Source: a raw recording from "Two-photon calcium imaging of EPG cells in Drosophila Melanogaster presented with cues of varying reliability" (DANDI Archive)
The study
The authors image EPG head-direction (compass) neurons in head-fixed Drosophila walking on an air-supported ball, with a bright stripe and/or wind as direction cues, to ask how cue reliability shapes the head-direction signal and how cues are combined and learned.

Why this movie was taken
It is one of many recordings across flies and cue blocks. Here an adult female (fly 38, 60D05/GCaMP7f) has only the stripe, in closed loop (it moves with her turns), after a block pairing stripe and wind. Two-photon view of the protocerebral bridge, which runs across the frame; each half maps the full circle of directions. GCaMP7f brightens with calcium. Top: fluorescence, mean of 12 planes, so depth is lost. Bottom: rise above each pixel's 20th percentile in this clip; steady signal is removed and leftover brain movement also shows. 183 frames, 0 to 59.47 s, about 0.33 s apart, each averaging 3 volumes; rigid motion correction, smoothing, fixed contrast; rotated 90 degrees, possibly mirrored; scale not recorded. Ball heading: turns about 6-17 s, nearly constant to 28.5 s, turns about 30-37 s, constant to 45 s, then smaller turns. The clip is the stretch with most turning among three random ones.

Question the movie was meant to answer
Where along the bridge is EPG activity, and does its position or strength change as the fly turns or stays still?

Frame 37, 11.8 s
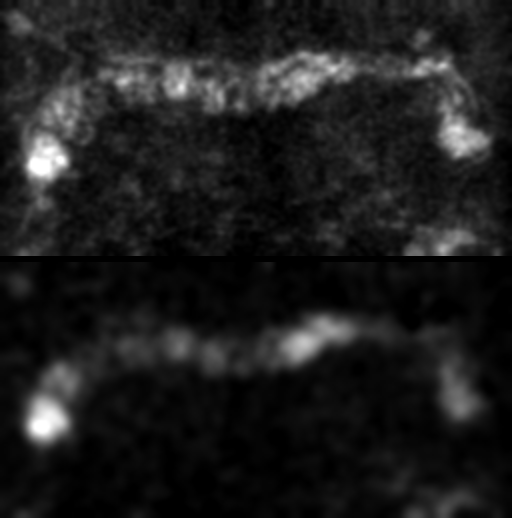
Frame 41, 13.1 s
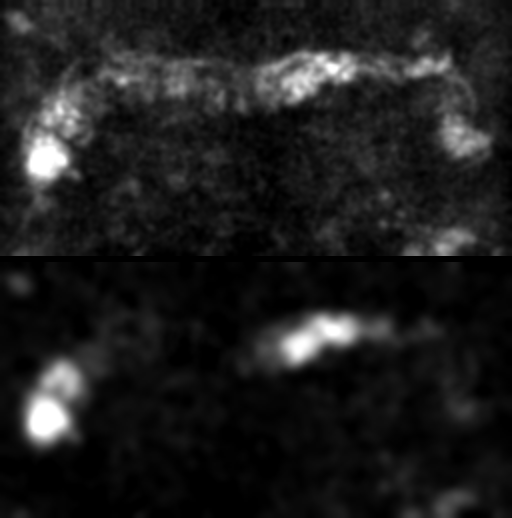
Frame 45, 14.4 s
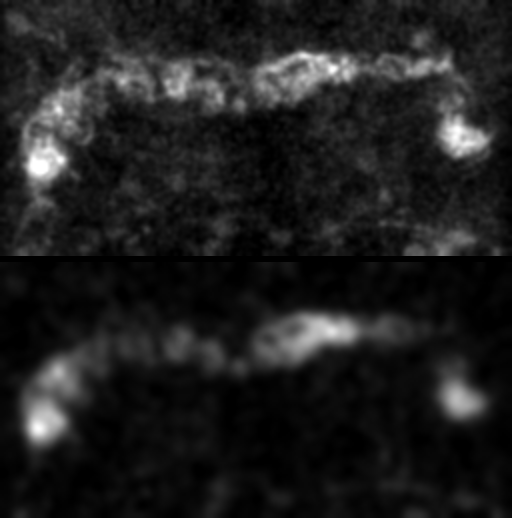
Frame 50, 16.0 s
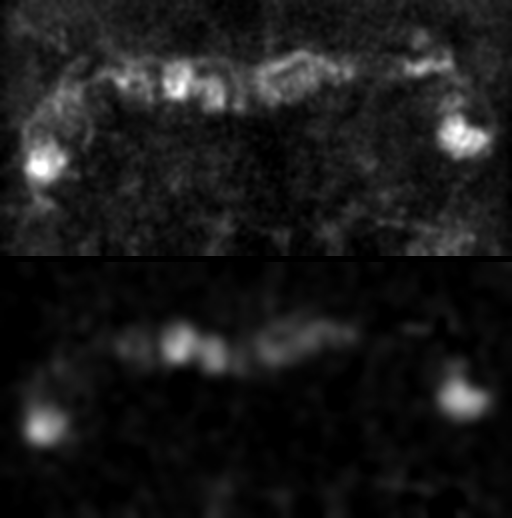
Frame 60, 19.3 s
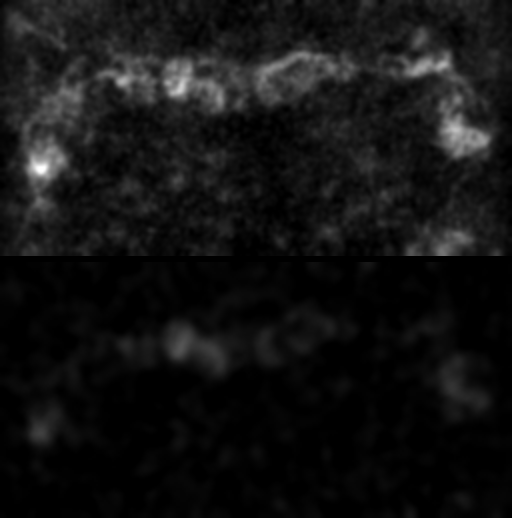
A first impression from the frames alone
Two compass positions are active together and trade strength, with a winner emerging in about one frame. Frames and notes: at 11.8 s both matched zones are raised. From 11.8 to 12.7 s the newer pair weakens while the older one briefly recovers, and by 13.1 s only the newer pair remains, much stronger. At 31.4-32.3 s the same zones compete again and the original wins by 32.7 s. Established: ring attractors with broad inhibition should hold one bump. Inference: two candidate headings coexist for up to a second or more before winner-take-all, perhaps because self-motion and stripe or a learned wind-era offset disagree. Alternatives are unsampled rapid turns, frame averaging and GCaMP7f decay, but recovery of the old peak fits poorly with decay alone.

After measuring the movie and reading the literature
Broad compass activity, no clear rival headings
What looked like two rival headings lit at once in a fly's compass mostly includes lit ground between them, so it fits one bump at the map's wrap-round point or a briefly flattened signal better than two separate headings, although three or four one-third-second frames stay ambiguous.

The tests that would decide this, full-rate ball heading and single volumes, are not available. What follows is a judgement from averaged images.

Each half of the protocerebral bridge carries a full circle of directions, so a heading at the wrap-round point lights the middle of the bridge and both tips together. The first reader saw two zones lit at once and proposed two competing headings.

Seen: both zones are raised from 10.1 to 12.7 s, and the older one regains strength for one frame at 12.1 s (+0.11, while the newer falls 0.10), above still-period variation. Reference structures stay steady, so in-plane motion does not explain it.

The main objection is the ground between the zones. Two separate bumps should leave the seam dim. Mixing real frames of the two positions, with noise, predicts a seam-to-flank ratio of at most 0.92 (97.5th percentile). It is exceeded in 8 of 9 frames of the first episode and 7 of 8 of the second. In the second the newer position's template gets no weight; the old zone alternates with the neighbouring seam.

This does not prove one bump sliding across the seam. A uniformly raised ring also gives ratios of 0.84-1.11, and frames 37-39 fit that equally well. The seam clearly dominates in only 2 of 9 frames of the first episode, against 5 of 8 of the second. Just before the seam lights, the fitted centre was moving away from it, and single-bump fits are poor there. Bump position also keeps no fixed offset to the ball heading. Frame 38 has two shallow opposite peaks after decay correction.

I therefore favour a single representation: a seam-position bump in the second episode (about 80%), and a seam bump or briefly flattened profile in the first (about 60%). True coexistence is left at 13% as the novel case. Averaging three volumes a frame, projecting twelve planes and indicator decay could all broaden a moving bump, and a sweep model could not be told from two bumps in a synthetic test. Heading every 1.5 s can hide reversals. The cause of the switches is untested.

Brief two-peaked frames at rapid relocation occur in 2 of 5 other movies; the detector is weak, so absences say little. The source paper fits one bump and drops poor fits; sliding and jumping of one bump are described in PMC5306390. Nothing is established as new. The stripe-against-wind explanation is untested, since no conflict was imposed in this block.

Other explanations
Chances for episode 1 where given.
1) Flattened, low-certainty profile without fast movement: fits 37-39 as well as any model; part of the 60% above and not separable from blur.
2) True coexistence and winner-take-all: for it, frame 38, two-peak flags at 36, 37, 38, 40 and 98, and single-bump fits are poor; two peaks riding on a raised ring are not excluded. Against it, simple A+B underpredicts the seam in 8 of 9 frames. About 15%.
3) Unsampled rapid reversals of heading moving one bump towards A and back: would explain the re-rises at 38 and 97-101; untestable with heading every 1.5 s. About 20% as the main cause of episode 1, likelier for episode 2.
4) Decay of the old position alone: rejected for the re-rises (A +0.11 at 38; 0.37 to 1.03 over 98-101), but it can broaden profiles.
5) Motion or focus artefact: under 5%; axial movement not directly measured.
6) Stripe against learned wind-era offset: untested. The offset is unstable (item c), which neither shows nor excludes it.

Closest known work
Nearest opened: PMC12321575 (in part), same data; bump width and amplitude vary, poor single-bump fits dropped. Differs: no two-bump analysis found.
PMC5306390 (opened in part, model): cites Seelig and Jayaraman 2015 for the bump locking to one of two stripes, jumping between them, and fading then reappearing. Differs: two cues there, one here.
PMC11365315 (opened in part, model): averaging at small cue conflict, winner-take-all at large. Differs: simulation with imposed cues.
PMC9584540 (abstract only): networks with several bumps.
PMC4704792: tried by id, not in the open collection.
Left as new: nothing established; only the ambiguous frames 36-40 and 98.

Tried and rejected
One against two von Mises fits: two always fits better, with more parameters; k often at its lower bound.
Decay-plus-sweep against two bumps: two-bump SSE was lower in the data (episode 1: 5.30 against 6.32; episode 2: 2.95 against 3.65), but also in a still control (1.13 against 1.41), and a synthetic two-bump control was fitted as well by a sweep (1.41 against 1.45), so it cannot discriminate.
Two-peak detector: 20% recall here.
A+B template R2: held-out synthetic gives 0.42 (5-95%: 0.11-0.66), so 0.19-0.39 in frames 36-40 does not exclude coexistence.
First seam test lacked noise and gave 0.48-0.85, which every claimed frame exceeded; with noise and more frames the limit rose to 0.92, and 38 and 100 no longer exceed it. Limits: scaled per position, seam noise 0.05-0.07, zones and frames chosen after seeing the data, frames not independent.

